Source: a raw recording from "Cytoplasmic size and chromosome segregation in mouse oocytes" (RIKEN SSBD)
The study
The authors artificially halve or double the cytoplasm of mouse oocytes, film controls alongside, and ask whether cytoplasmic size affects the acentrosomal spindle and the chromosomes in meiosis I.

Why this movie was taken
It is one of many recordings made to compare oocytes of different cytoplasmic size. Whether this oocyte is halved, doubled or a control was not recorded, nor was its stage at the first frame. Left panel: confocal fluorescence, a maximum projection of 11 planes 4 µm apart, so depth is lost. Green (EGFP) is probably spindle microtubules and magenta (mCherry) probably chromosomes; both are inferred, as the archive names no markers. Right panel: transmitted light, middle plane only. Field 53 µm, 0.119 µm per pixel, so the whole cell may not fit. 200 frames, about 5.03 min apart, 0 to 1000 min; 23 are missing and black. Jumps of the whole field are probably the microscope re-centring. Images are smoothed, gamma 0.8, with one fixed contrast per channel; bleaching is uncorrected. The recording was not chosen for its content and may be uneventful.

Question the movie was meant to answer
How do the spindle and chromosomes behave over time in this oocyte, and does that behaviour depend on cytoplasmic size?

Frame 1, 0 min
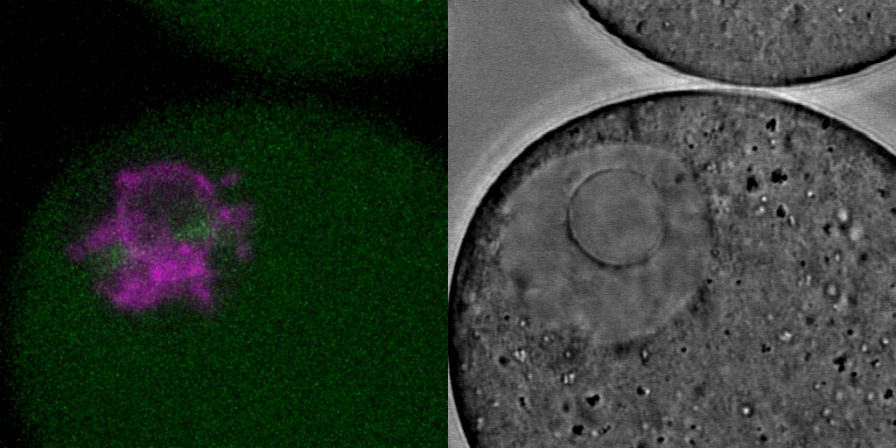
This is a mouse oocyte, and it is at the germinal vesicle (GV) stage or just beginning nuclear envelope breakdown. A fully grown oocyte waits in prophase I with paired homologues (bivalents) in a large nucleus. When Cdk1 is activated, the envelope breaks down. The oocyte has no centrosomes, so in other work its microtubules are seen to form around the chromosomes and from many acentriolar organizing centres, then sort into a bipolar spindle. The bivalents align, the spindle moves to the cortex, and anaphase I places one set of homologues in a small polar body. The experiment asks whether cytoplasmic volume, which sets the supply of spindle components and dilutes nuclear factors, changes spindle assembly and the fidelity of this division.

The GV remains a clear, organelle-poor area about 25 µm across, lying off-centre near the cortex, and its nucleolus is still sharply bounded. The chromatin rings the nucleolus and gathers in clumps beside it; in other studies this surrounded-nucleolus arrangement marks oocytes competent to mature. The GV border looks irregular, and faint EGFP patches lie among the chromatin, probably the first microtubules, so breakdown may have started. No spindle exists yet. The oocyte extends beyond the field, so its size class cannot be judged.

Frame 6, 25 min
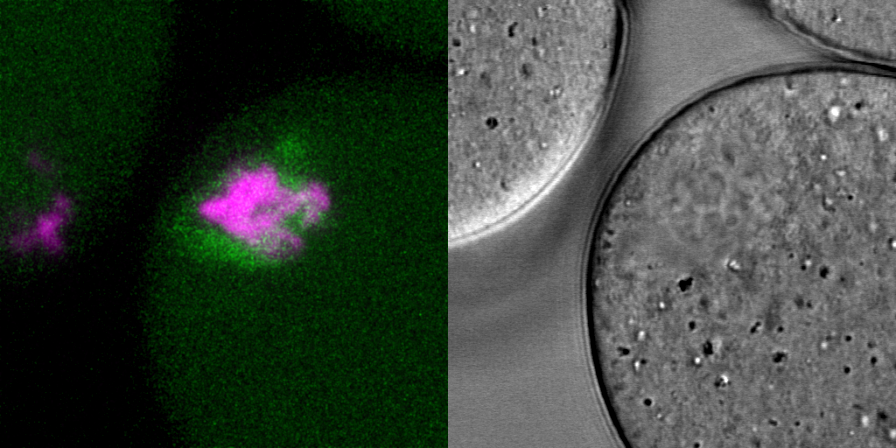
The oocyte has gone through nuclear envelope breakdown and is starting to build its spindle. By 10 min the GV outline and nucleolus are gone and granular cytoplasm has entered the nuclear area. The chromatin ring around the nucleolus has collapsed too, so this is not just a focus change. Cdk1 activity probably drives both the disassembly and the condensation: the chromatin becomes brighter and thicker, then draws in from about 22 to 15 µm across by 25 min, still an irregular cluster without resolved bivalents.

Microtubules follow with a short lag. Little EGFP is concentrated near the chromatin at 10 min; a patch appears beside it at 15 min, and by 25 min a stronger band flanks the opposite side. This fits nucleation by acentriolar organizing centres plus chromatin-derived Ran-GTP, though neither is labelled. There are no defined poles yet. The faint EGFP at 0 min did not persist, so my reading of it as the first microtubules is now doubtful.

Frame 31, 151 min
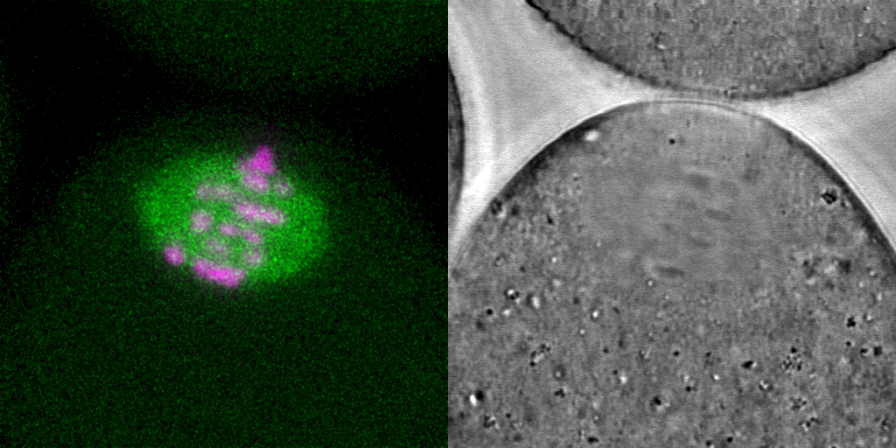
The oocyte has turned its loose microtubule cloud into an early bipolar spindle, while its chromosomes move from a clump to a broad belt. By 45 min the chromatin splits into several clusters around a growing microtubule mass. By 65 min it resolves into separate bodies, probably bivalents, mostly around the rim of a microtubule ball. Other work describes such a surface arrangement, the prometaphase belt, as exposing kinetochores to microtubules; arm-pushing by chromokinesins is a likely cause.

The microtubule mass first stretches, from about 18 µm at 55 min to 22 µm by 95 min, while chromosomes still lie around its ends. Between about 80 and 111 min the chromosomes leave those ends and draw into a band across the middle, so microtubules come to extend beyond them on both sides. By 151 min the spindle is a more slender oval about 23 µm long with blunt poles. Kinesin-5 sliding of antiparallel microtubules probably drives this elongation. Many chromosomes now lie lengthwise along the axis, consistent with bivalents pulled toward opposite poles, but several remain at the spindle edge and no tight plate has formed. The spindle lies roughly parallel to the nearby cortex, with no anaphase yet.

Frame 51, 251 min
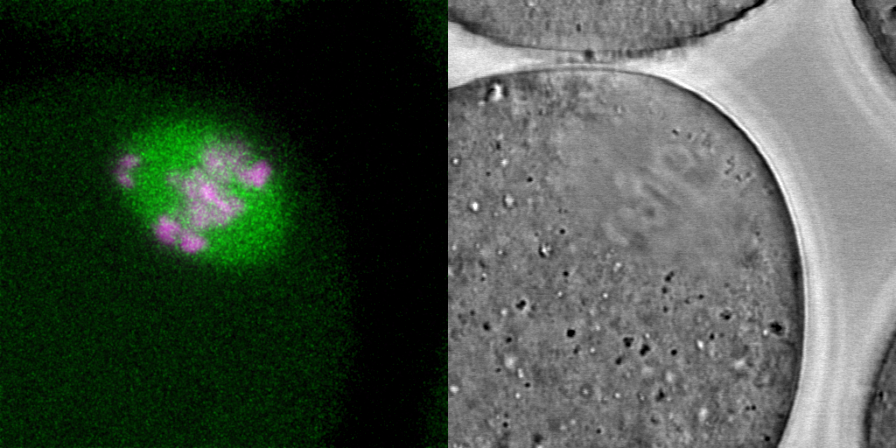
The oocyte keeps its bipolar spindle, but its chromosomes have not settled at the equator, so this is still prometaphase, about 4 h after envelope breakdown. The spindle stays about 21 to 23 µm long with blunt poles, so the supply and loss of microtubules are probably near balance.

The chromosomes first loosen from the belt. From 186 to 216 min they spread over much of the spindle, several close to one pole, so the lengthwise bivalents at 151 min probably lacked stable attachments. In other mouse oocytes, kinetochore attachments are corrected repeatedly for hours before they stabilise. By 251 min most chromosomes gather in a mid-spindle band, suggesting congression, though some tightening could come from spindle tilt in the projection. One chromosome remains beside a pole and a pair sits at the spindle edge. Such stragglers could keep the checkpoint active, and no anaphase is seen. The spindle still lies near the cortex, roughly parallel to it.

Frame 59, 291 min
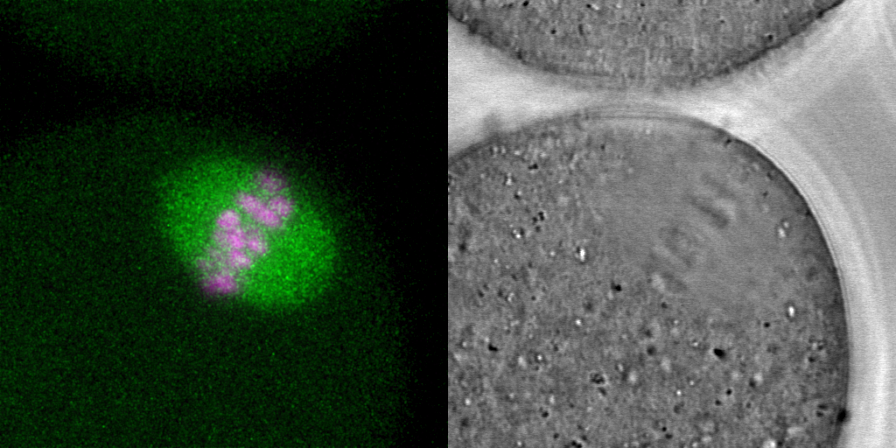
The oocyte completes most of its chromosome congression in this interval and now holds a metaphase-like plate, about 4.7 h after envelope breakdown. The pole-side straggler is still present at 256 min, lies partway in at 261 min and has joined the equatorial group by 266 min. It covers roughly 6 µm along the axis in about 15 min. The plate is nearly as shallow by 271 min as it will be at 291 min. Such a return probably reflects kinetochore capture and motor transport toward the equator, such as by CENP-E, followed by bi-orientation.

By 291 min the chromosomes form a band across the spindle's full width, and transmitted light shows several as parallel rods along the spindle axis, as expected for bivalents under tension from both poles. The spindle stays about 22 µm long, so tilt alone is unlikely to explain the tightening. The plate is still uneven, with chromosomes at both spindle edges. No anaphase is seen, and the spindle remains roughly parallel to the nearby cortex. Checkpoint silencing cannot be judged from these markers.

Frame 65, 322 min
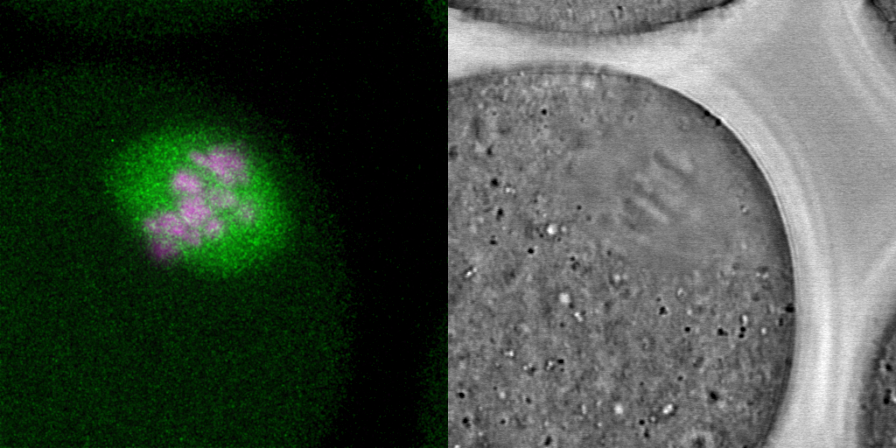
The oocyte holds its metaphase-like plate for a short time, but does not keep it tight and does not enter anaphase, about 5.2 h after envelope breakdown. The chromosomes are most compact from about 296 to 307 min, in a band roughly 5 µm deep along the spindle axis. By 317 to 322 min the band is looser, with fainter chromosomes lying toward one pole. Spindle tilt could broaden a projected plate, but the spindle is again about 22 µm long at 322 min, so some real displacement is likely, probably from chromosome oscillation or renewed attachment correction.

Several bivalents still appear in transmitted light as parallel rods along the axis, so most are probably still pulled from both poles and the homologues have not separated. A chromosome also remains at one spindle edge throughout. My description of congression as mostly complete at 291 min therefore holds only provisionally. The spindle remains blunt-ended and roughly parallel to the nearby cortex, without a clear sign of turning its pole outward.

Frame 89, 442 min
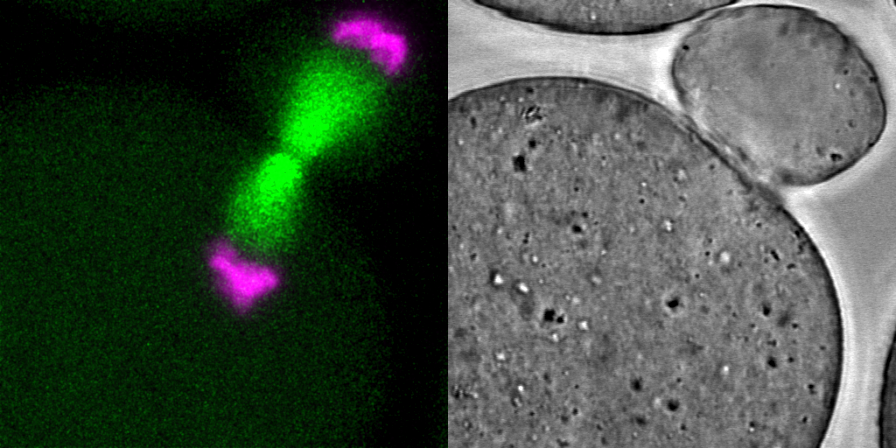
The oocyte has divided its chromosomes and is finishing a strongly asymmetric cytokinesis, about 7.2 h after envelope breakdown. From 342 to 402 min the spindle looks rounder and roughly 20 bodies, about the mouse bivalent number, stand apart. This fits a spindle tilted toward the viewer, so the plate is seen partly face-on, and my reading of the looser band at 322 min as real displacement is now weaker.

Anaphase begins around 412 to 417 min, when smaller, more numerous bodies start drawing into two groups. APC/C activation probably freed separase to cut arm cohesin. By 422 min the groups still overlap while the cortex bulges beside the spindle, not at its end. By 427 min two clear sets lie about 14 µm apart across a dense midzone, reaching 28 µm at 437 min and 32 µm at 442 min, one in a polar body roughly 25 µm long. In other mouse oocytes protrusion likewise starts during anaphase I (PMC6168559). No lagging chromosome is visible, but equal segregation cannot be counted.

The division axis swings by about 60° in the image between 422 and 442 min, so the spindle turns outward during anaphase, not before it. Microtubules form a dense hourglass through the neck, probably antiparallel bundles squeezed by an actomyosin ring.

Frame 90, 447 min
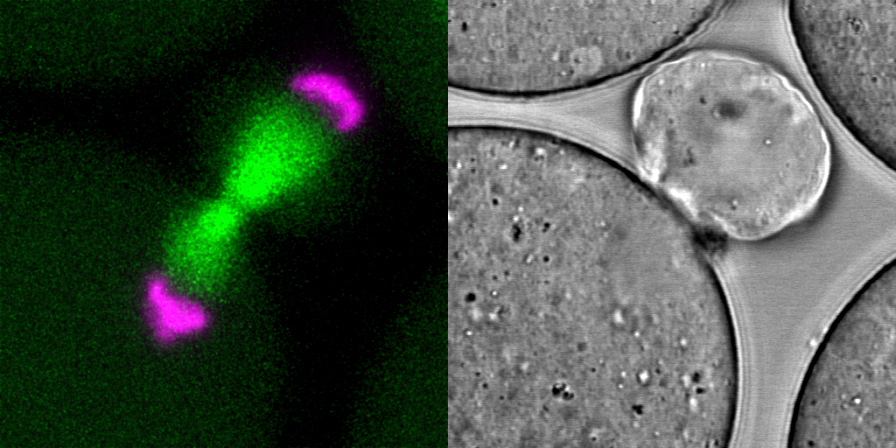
The oocyte has stopped pushing its chromosome sets apart and is now in telophase I, holding them while the division site matures. The two masses remain about 32 µm apart, as at 442 min, so anaphase elongation ended by then. The set in the polar body has become a smoother crescent capping its spindle half, and the oocyte's set keeps its V shape; neither shows a visible straggler.

The central spindle still crosses the narrow neck, so the two cells remain linked by microtubules, and final separation cannot be claimed. EGFP in the neck itself holds steady, while the oocyte-side half dims only slightly, so microtubule loss has barely begun, if at all. The polar body's outline changes from smooth to rounder and angular, which may be its small cortex wrinkling under actomyosin tension, although a change of focal plane could contribute. Both chromosome sets stay compact, fitting the direct passage to meiosis II known from other oocytes.

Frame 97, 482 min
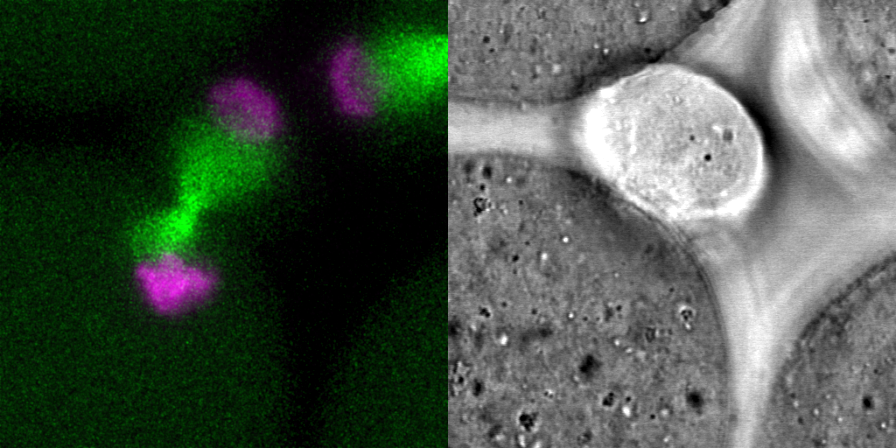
The oocyte is still in telophase I, and its spindle remnant is probably becoming a midbody, the bundle that persists where the two cells are pinched apart. EGFP was strong in both spindle halves at 447 min; by 482 min the polar-body half has lost about a third of its signal and become more diffuse, while the narrow neck keeps its own and the brightest bundle runs through it into the oocyte. This fits antiparallel microtubules persisting at the neck as others depolymerise. The bridge is still present, so abscission cannot be claimed.

The chromosome sets now lie about 22 µm apart instead of 32 µm, closing gradually after 452 min and fastest after 467 min. The polar-body set also widens from a crescent to a fainter oval, so the division axis has probably tilted as the oocyte rolls, though real shortening may contribute. Both sets stay compact, without visible nuclear re-formation.

A neighbouring oocyte brings a chromosome set capping dense microtubules into view, so it is probably in anaphase or telophase too.

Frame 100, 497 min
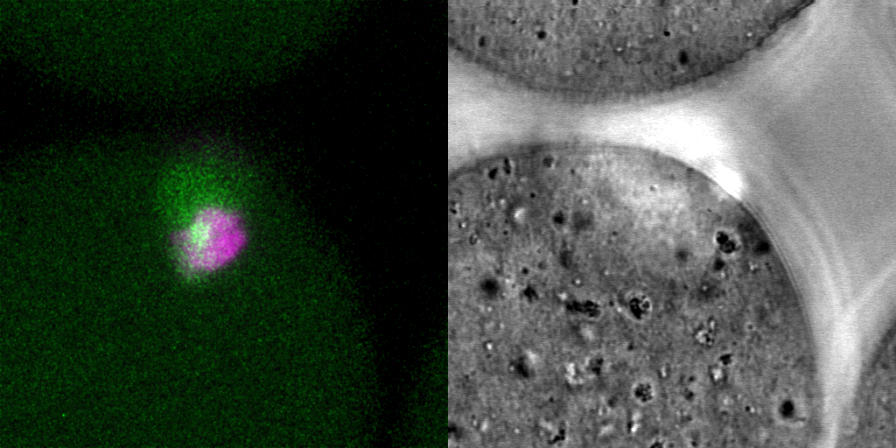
The oocyte keeps its chromosome set condensed as telophase I ends. The set stays a compact mass about 8 µm across, with no sign of nuclear re-formation, which fits a direct passage toward meiosis II. At 487 min the spindle remnant still linked the two cells. Its EGFP had become a narrow bundle reaching almost to the oocyte's chromosomes, with the half-spindle on that side reduced, so microtubules there were probably depolymerising, or the axis was tilting further.

By 497 min the polar body is no longer seen in focus beside the oocyte, but it was probably not resorbed. The two sets had already closed to about 19 µm in projection by 487 min, and a pale blurred patch now straddles the cortex where the polar body lay. The oocyte is therefore probably rolling and carrying the polar body over its face, out of the focal plane. A faint mCherry haze outside the cortex may be the polar-body set, out of focus. Abscission therefore cannot be judged.

The dense EGFP spot overlapping the chromosomes is probably the remnant bundle seen nearly end-on, though early meiosis II microtubules are possible.

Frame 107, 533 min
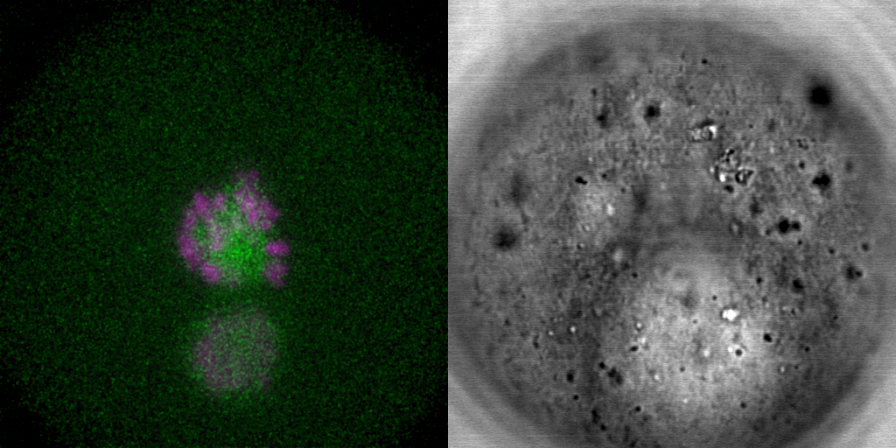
The oocyte has entered meiosis II without visible nuclear re-formation, and is starting a new spindle. The chromosome mass is compact at 503 min, becomes lobed by 508 to 513 min, and by 523 min has resolved into separate chromosomes spread over about 12 µm, roughly 105 min after anaphase began. In other mouse oocytes a compact interkinesis also precedes this individualisation, about 80 min after anaphase onset (PMC6680117). The dense EGFP spot, probably the old spindle remnant, fades by 513 min. EGFP then strengthens among the chromosomes, so by 533 min they mostly ring a microtubule mass with no clear poles. This resembles the prometaphase arrangement at 65 min, and probably reflects renewed Cdk1 activity with nucleation around chromatin. Turning of the cell could exaggerate the spreading, but not create individual chromosomes.

The polar body, a pale blurred disc in transmitted light, drifts across the oocyte's face between 497 and 533 min, so the oocyte is rolling. Its chromatin returns to view by 528 min at the same place as a smooth, faint disc about 10 µm across, so it may have decondensed, though defocus could also blur it. No clear bridge is visible, but abscission remains unproven.

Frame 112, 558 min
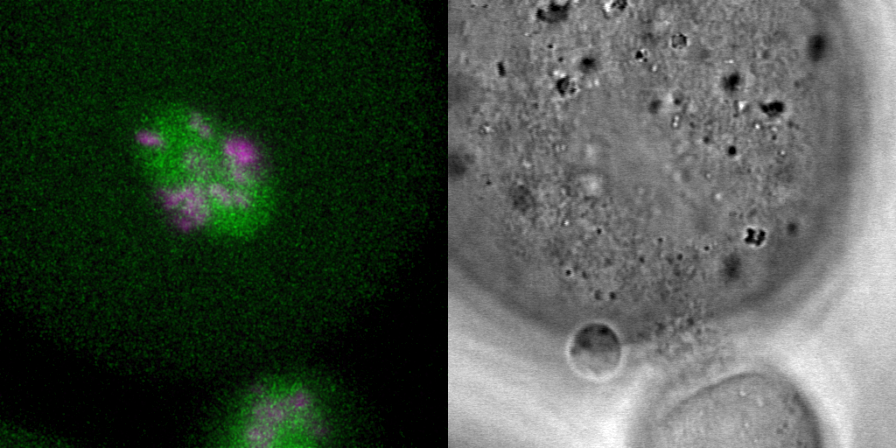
The oocyte is turning its meiosis II microtubule mass into a bipolar spindle, within about 25 min of the unpolarised ball at 533 min. The mass becomes oval by 543 min and reaches roughly 18 µm long by 558 min, and organelles are sparse around it. Kinesin-5 sliding and sorting of microtubules probably drive this, as proposed for meiosis I; elongation is faster here, although rotation into the image plane may exaggerate it. Blunt ends emerge before the chromosomes align. At 543 to 548 min they lie mostly as a belt at the spindle's sides, but by 558 min they form uneven clusters, with one close to a pole, so this is prometaphase II with attachments probably still unstable.

The polar body now lies beside the oocyte, its cortex distinct, but granular material lies between them and abscission remains unproven. Its chromatin looks clumped within diffuse EGFP, so the smooth disc at 528 min was probably defocus rather than decondensation. The EGFP may be microtubules, but no organised spindle is visible there.

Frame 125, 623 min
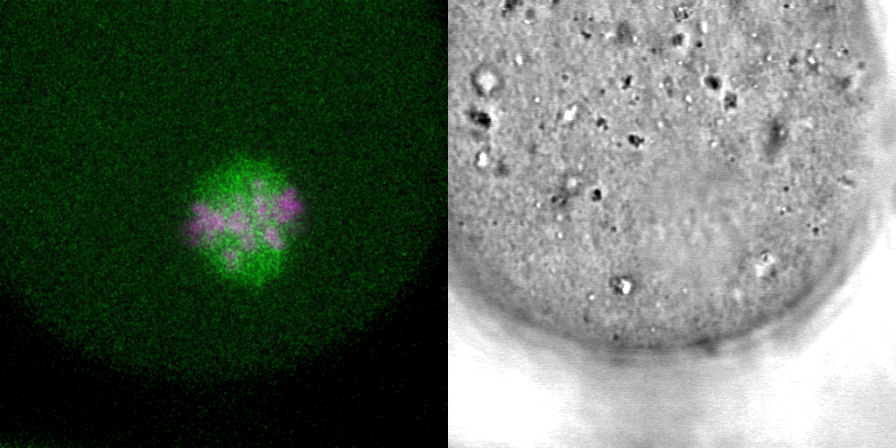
The oocyte has congressed its chromosomes in meiosis II and now holds a metaphase-like plate, but an imperfect one. The scattered clusters at 558 min gather by 578 min into a band across the spindle, which is clearest at 588 min and persists through 613 min. Motor transport and bi-orientation of sister kinetochores probably drive this; in other mouse oocytes congression is likewise faster in meiosis II than in meiosis I (PMC6680117), and Emi2 then holds APC/C inactive until fertilisation. By 623 min the band is less even, with at least one chromosome toward the pole nearer the cortex, so attachments may still be adjusting. The spindle shortens from about 18 to 16 µm into a rounder barrel, although tilt probably contributes. Its axis turns by about 40° after 603 min, perhaps because the whole cell rolls.

The probable polar body assembles a dense, elongated microtubule array, already visible at its edge by 563 min and about 20 µm long at 578 min, with scattered condensed chromosomes. It coincides with the polar body's out-of-focus outline. This suggests the polar body also re-entered M phase, but did not align its chromosomes. It is later out of view.

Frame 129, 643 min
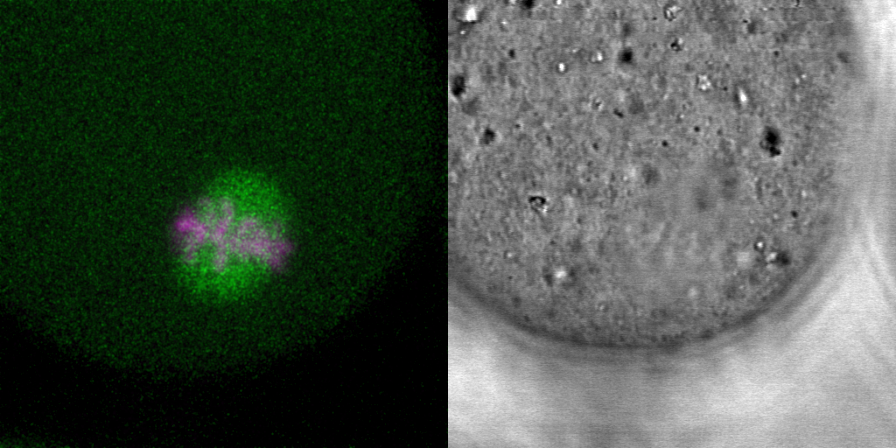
The oocyte is still correcting its meiosis II chromosome alignment, and by 643 min it has restored a more even metaphase-like plate. The chromosome noted near the cortex-facing pole at 623 min stays there through 633 min, about 6 to 7 µm from the equatorial group. By 638 min it is no longer seen at the pole, though one chromosome lies at the spindle edge, and by 643 min no separate straggler is visible. The pole-side chromosome probably gained a more balanced attachment and was carried to the equator, much as in meiosis I, although tilt could hide one in the projection.

Several chromosomes lie as parallel rods along the axis at 633 to 638 min, suggesting pull from both poles. The spindle keeps its roughly 16 µm barrel shape while its axis turns by some 30°, from cell rolling or spindle rotation, so microtubule gain and loss seem balanced. No sister separation is seen. This fits an approach to metaphase II arrest, but a longer hold is needed to show it.

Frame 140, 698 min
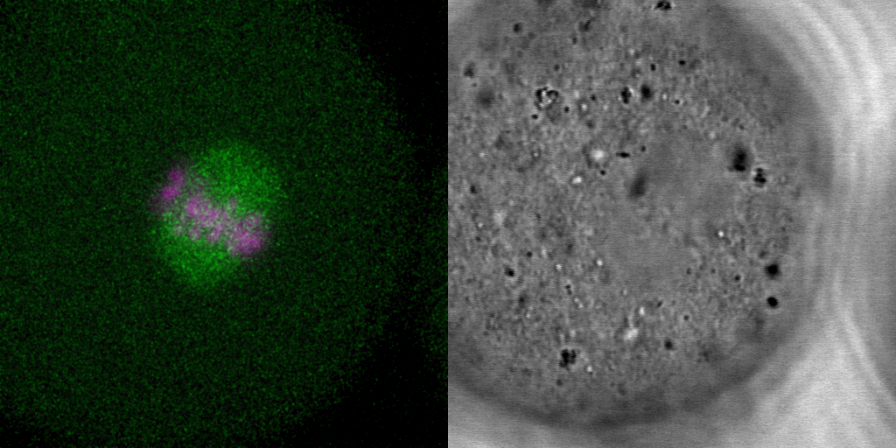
The oocyte holds its meiosis II spindle at a metaphase-like plate without separating sister chromatids, which strengthens the case for metaphase II arrest. About two hours have passed since a plate first formed near 578 min. In other oocytes, Emi2, maintained by Mos-MAPK signalling, keeps APC/C inactive so cohesin holds sisters together until fertilisation; these markers cannot show that directly.

The plate is not static. By 663 to 673 min its chromosomes spread apart within the spindle, then line up as rods along the axis at 678 min and regather into a band by 688 min. Tilt or continuing attachment correction could explain this. One chromosome still sits at the plate's outer edge at 698 min. The spindle remains a blunt barrel about 16 to 18 µm long, suggesting steady microtubule turnover.

Its gap from the nearest visible cortex widens late, but organelle patterns shift too, so the cell probably rolled rather than the spindle retreating inward. Faint EGFP and mCherry outside the cortex from 663 to 688 min are probably the polar body, although a neighbour is possible.

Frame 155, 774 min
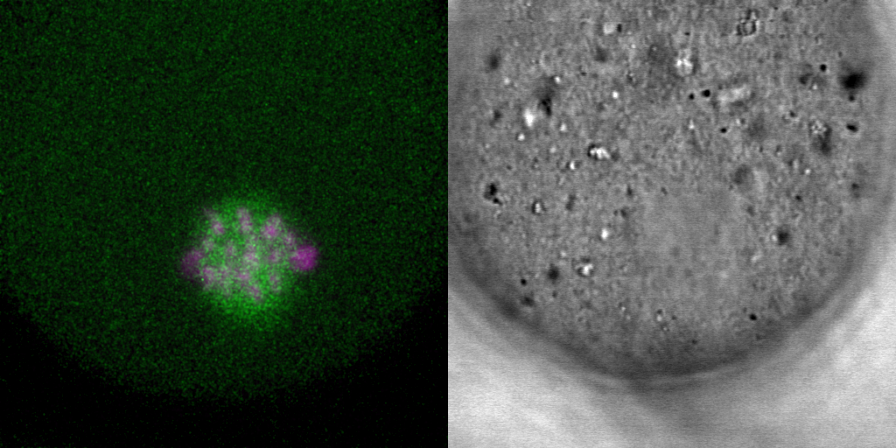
The oocyte keeps its chromosomes at the meiosis II equator without separating sisters, which further supports metaphase II arrest, now over three hours after a plate first formed. The uneven plate at 724 min becomes a narrow band by 764 min, about 4 µm deep, across an 18 µm spindle. Balanced pulling on sister kinetochores probably maintains it, and chromosomes appear as parallel rods along the axis at 734 min. Two chromosome groups still project beyond the spindle's sides.

By 774 min the chromosomes look scattered, but the spindle has most likely tilted. The groups at the spindle's sides stay in place while the rest open into an oval, and the spindle foreshortens to about 15 µm. Anaphase would instead give two separating sets. The spreading at 663 to 673 min was therefore probably tilt too. Cell rolling could explain this and the earlier in-plane turns.

The curve of the cortex fits an oocyte about 60 µm across. Other work gives 70 to 80 µm for mouse oocytes (PMC4728387), and halving the volume of a 75 µm oocyte would leave about 60 µm, so this hints at a halved oocyte, unless the planes miss its widest part.

